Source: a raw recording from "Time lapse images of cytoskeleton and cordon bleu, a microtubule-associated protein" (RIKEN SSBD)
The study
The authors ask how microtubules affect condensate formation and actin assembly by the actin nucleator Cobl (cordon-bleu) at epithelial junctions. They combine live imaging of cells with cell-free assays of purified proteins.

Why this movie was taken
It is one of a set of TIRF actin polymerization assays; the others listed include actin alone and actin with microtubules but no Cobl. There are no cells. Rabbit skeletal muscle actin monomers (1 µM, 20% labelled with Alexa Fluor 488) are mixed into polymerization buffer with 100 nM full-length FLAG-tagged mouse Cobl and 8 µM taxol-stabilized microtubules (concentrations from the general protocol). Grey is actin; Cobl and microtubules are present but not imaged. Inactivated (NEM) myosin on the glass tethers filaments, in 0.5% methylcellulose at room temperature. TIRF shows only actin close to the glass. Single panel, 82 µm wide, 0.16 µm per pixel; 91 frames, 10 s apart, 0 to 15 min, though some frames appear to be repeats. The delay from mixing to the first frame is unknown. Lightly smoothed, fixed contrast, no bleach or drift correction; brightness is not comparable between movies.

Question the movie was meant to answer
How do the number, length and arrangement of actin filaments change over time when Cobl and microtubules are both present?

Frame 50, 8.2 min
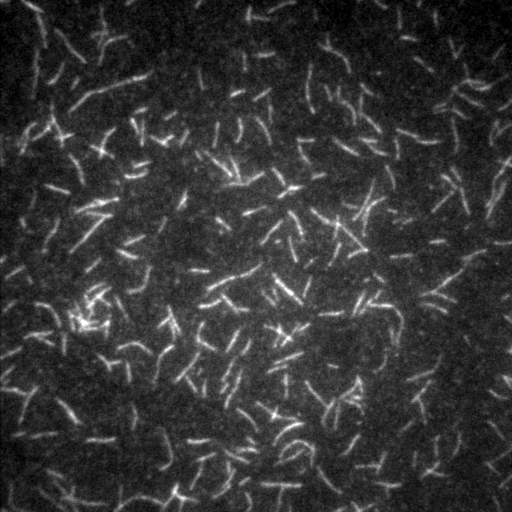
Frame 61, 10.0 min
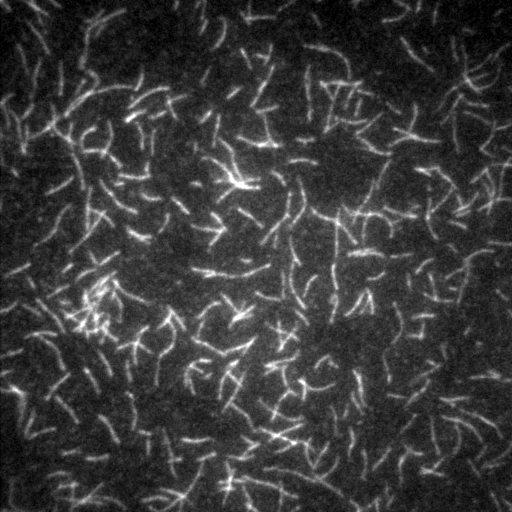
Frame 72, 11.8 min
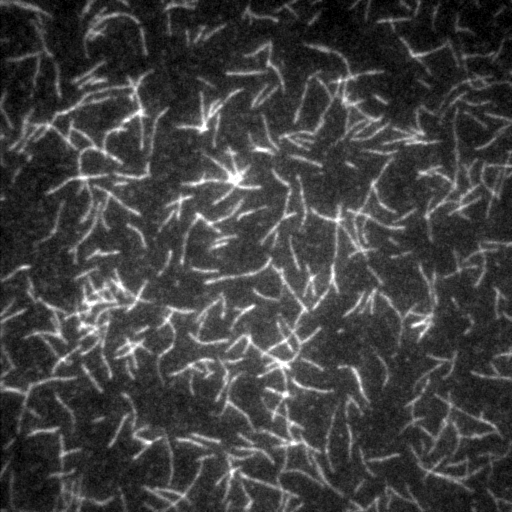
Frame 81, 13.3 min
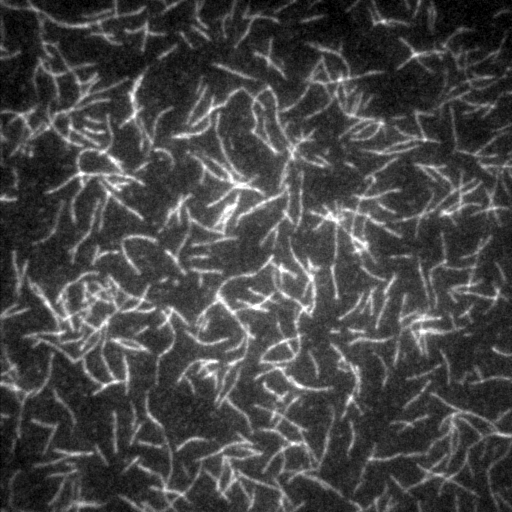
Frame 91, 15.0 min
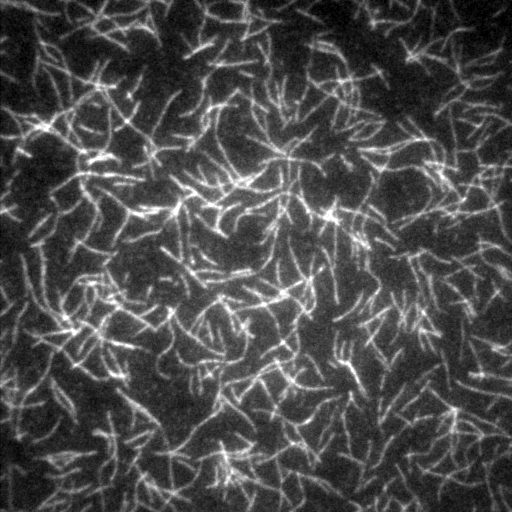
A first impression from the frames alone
One small actin node stays in place for about 7 min while most other foci turn over. An inverted V is present here at 8.2 min. From about 9.0 min to the end, its vertex is a compact spot brighter than a single filament, at nearly the same place, with a curved tail hanging below it in almost the same shape. Side arms come and go: a right-hand chain at 10.7-11.0 min, a short right arm at 11.8 min, other strands at 13-15 min. The notes followed only the early annealing of the tail and missed how long the vertex lasts. Other foci in the movie disperse in 1-3 min or shift. A small point that holds actin for minutes while exchanging partners is what a surface-bound Cobl-microtubule condensate might look like (inference), but a myosin clump would look the same.

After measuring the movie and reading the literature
A long-lived actin crossing, ordinary in this assay
A bright spot where actin filaments meet does stay within about a micrometre for some six minutes, but similar long-lived crossings also form with actin alone, so it is best read as filaments overlapping where they are held to the glass, not as evidence of Cobl or microtubules.

Two limits come first: myosin, Cobl and microtubules are not imaged, so what holds this junction is untested, and the control comparison rests mostly on one actin-alone movie.

The junction is real. From 8.8 min to the end a bright vertex with a curved tail sits left of centre. Its brightest point scatters by 0.2-0.4 µm in a field that drifts about 0.3 µm, and it is brighter than single filaments. Discarding 23 near-duplicate frames leaves 29 independent images. It is visible in single raw frames, so projection or averaging did not create it, though it was chosen after the fact from stills.

It behaves as overlapping filaments rather than a fixed body. The tail's lower part predates the node and keeps its form from about 5 min. Short mobile filaments arrive at 7-8 min and the tail reaches them at about 8.8 min; nothing compact is there beforehand. Later the brightest point steps by about 1 µm, total range 1.4 µm, exceeding the first reader's limit for a fixed vertex.

Nor is it unique. Most foci are brief, but 17 of 89 last at least 6 min. Because brightness alone also picks bundled filaments, I required three or more arms in at least half the detections. Then 11 of 89 foci in this movie pass, including the node, as do 4 of 97 and 7 of 90 in its replicates. In actin alone 7 of 66 and 1 of 36 pass, and with microtubules only 0 of 40. A four-armed cross in actin alone holds from frame 60 to 91. At similar actin coverage, 4 of 134 pass with Cobl and 8 of 142 without.

Some numbers lean the other way. Without density matching, Cobl movies pool to 22 of 276 against 8 of 142. At a looser threshold this movie exceeds every control (28 of 134 against at most 7 of 82), although its Cobl replicates do not. The microtubule-only movie has none. A modest Cobl effect on junction number is therefore not excluded; it is simply not shown, and neighbouring foci are not fully independent.

The best reading is that filaments held by inactivated myosin and pressed down by methylcellulose overlap and stay (inference). Methylcellulose is known to bundle actin unaided (PMC2443286), at higher actin concentration; only the lifetime of such crossings here is left as new. The source paper could not be found or read. The node lasts; the Cobl meaning is not supported.

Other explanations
1) Surface-bound Cobl-microtubule condensate or Cobl cluster. FOR: both proteins are present; arms change at a roughly constant place; small unmatched excess of long junctions with Cobl, and none in MT-only. AGAINST: actin alone gives comparable junctions in ctrl1; no excess at matched actin area; nothing compact at the site before frame 43; the brightest point steps about 1 µm. About 6%; labelled Cobl and microtubules are required and cannot be tested here.
2) Clump of NEM-myosin on the glass, a stronger form of the tethering explanation. FOR: present in every movie. AGAINST: the brightest point shifts. About 10%; needs labelled myosin.
3) Detection, display or repeated-frame artefact. AGAINST: visible in 29 unique raw frames; drift about 0.3 µm. About 1%.
4) Branch made by a contaminating branching protein. AGAINST: the V comes from separate filaments seen arriving. About 3%.

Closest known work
Nearest opened: PMC2443286 (passages): methylcellulose above about 0.2% bundles actin with no bundling protein. Same: 0.5% methylcellulose here, side-by-side overlap without an added crosslinker. Differs: about 9.5 µM F-actin, confocal and rheology, no tethering, no junction lifetimes.
PMC7522023 (passages): 1 µM actin, 0.3% methylcellulose, gliding on myosin 1b. Same: assay format. Differs: active myosin and Arp2/3 branches; no NEM-myosin passage returned.
PMC6195624 (passages): cingulin at crossing points of microtubules by TIRF. Same: protein at filament crossings. Differs: microtubules, fixed images, another protein.
PMC4543927 (passages): Lpd clusters bind actin and tether VASP in TIRF with 0.2% methylcellulose. Same: clustered protein binding filaments in vitro. Differs: another protein and question.
PMC4559358 (not opened; abstract): Cobl nucleates actin via three WH2 domains, calcium regulated.
Left as new: only that passive crossings can last at least 6 min in this assay; no paper opened gives such lifetimes. This is a minor technical point.

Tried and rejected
First lifetime count used a per-frame reference that rises with time and made the node look nearly unique (5.8 min, next 5.3 min); rejected for ending tracks early, replaced by a fixed reference. Its density measure falls with crowding and was not used.
Brightness-only counts (Cobl+MT 17/89, 4/97, 11/90; actin alone 6/36, 13/67; MT 5/40) include single and bundled filaments, so I added the arm test. It passed the node and the ctrl1 cross, and rejected a single filament (ctrl3 x389,y325; 0% of detections) and the tight MT-only focus (x60,y271; 8%).
Withdrawn: the V in ctrl3 (x67,y477) as a matched node. It looks persistent by eye, but its vertex wanders (SD 0.40/0.59 µm) and the arm test did not keep it from frame 60. The MT-only focus is withdrawn too.
Some ctrl1 candidates change arms or are in clusters, two of the seven are about 1 µm apart, and the Cobl lists also include close neighbours, so counts are foci, not independent junctions.
Node-box correlation put the node at the 39th, 92nd and 90th percentile of the field at frames 72, 84, 91. Main's duplicate removal leaves fewer detections per track, so its lifetimes are not perfectly comparable. FigS13A_MovieS10_MT3 was not opened (five-movie limit).
Projections only illustrate persistence and could exaggerate it; node and counts come from single frames. The node was picked from excerpted stills, so its selection is post hoc.

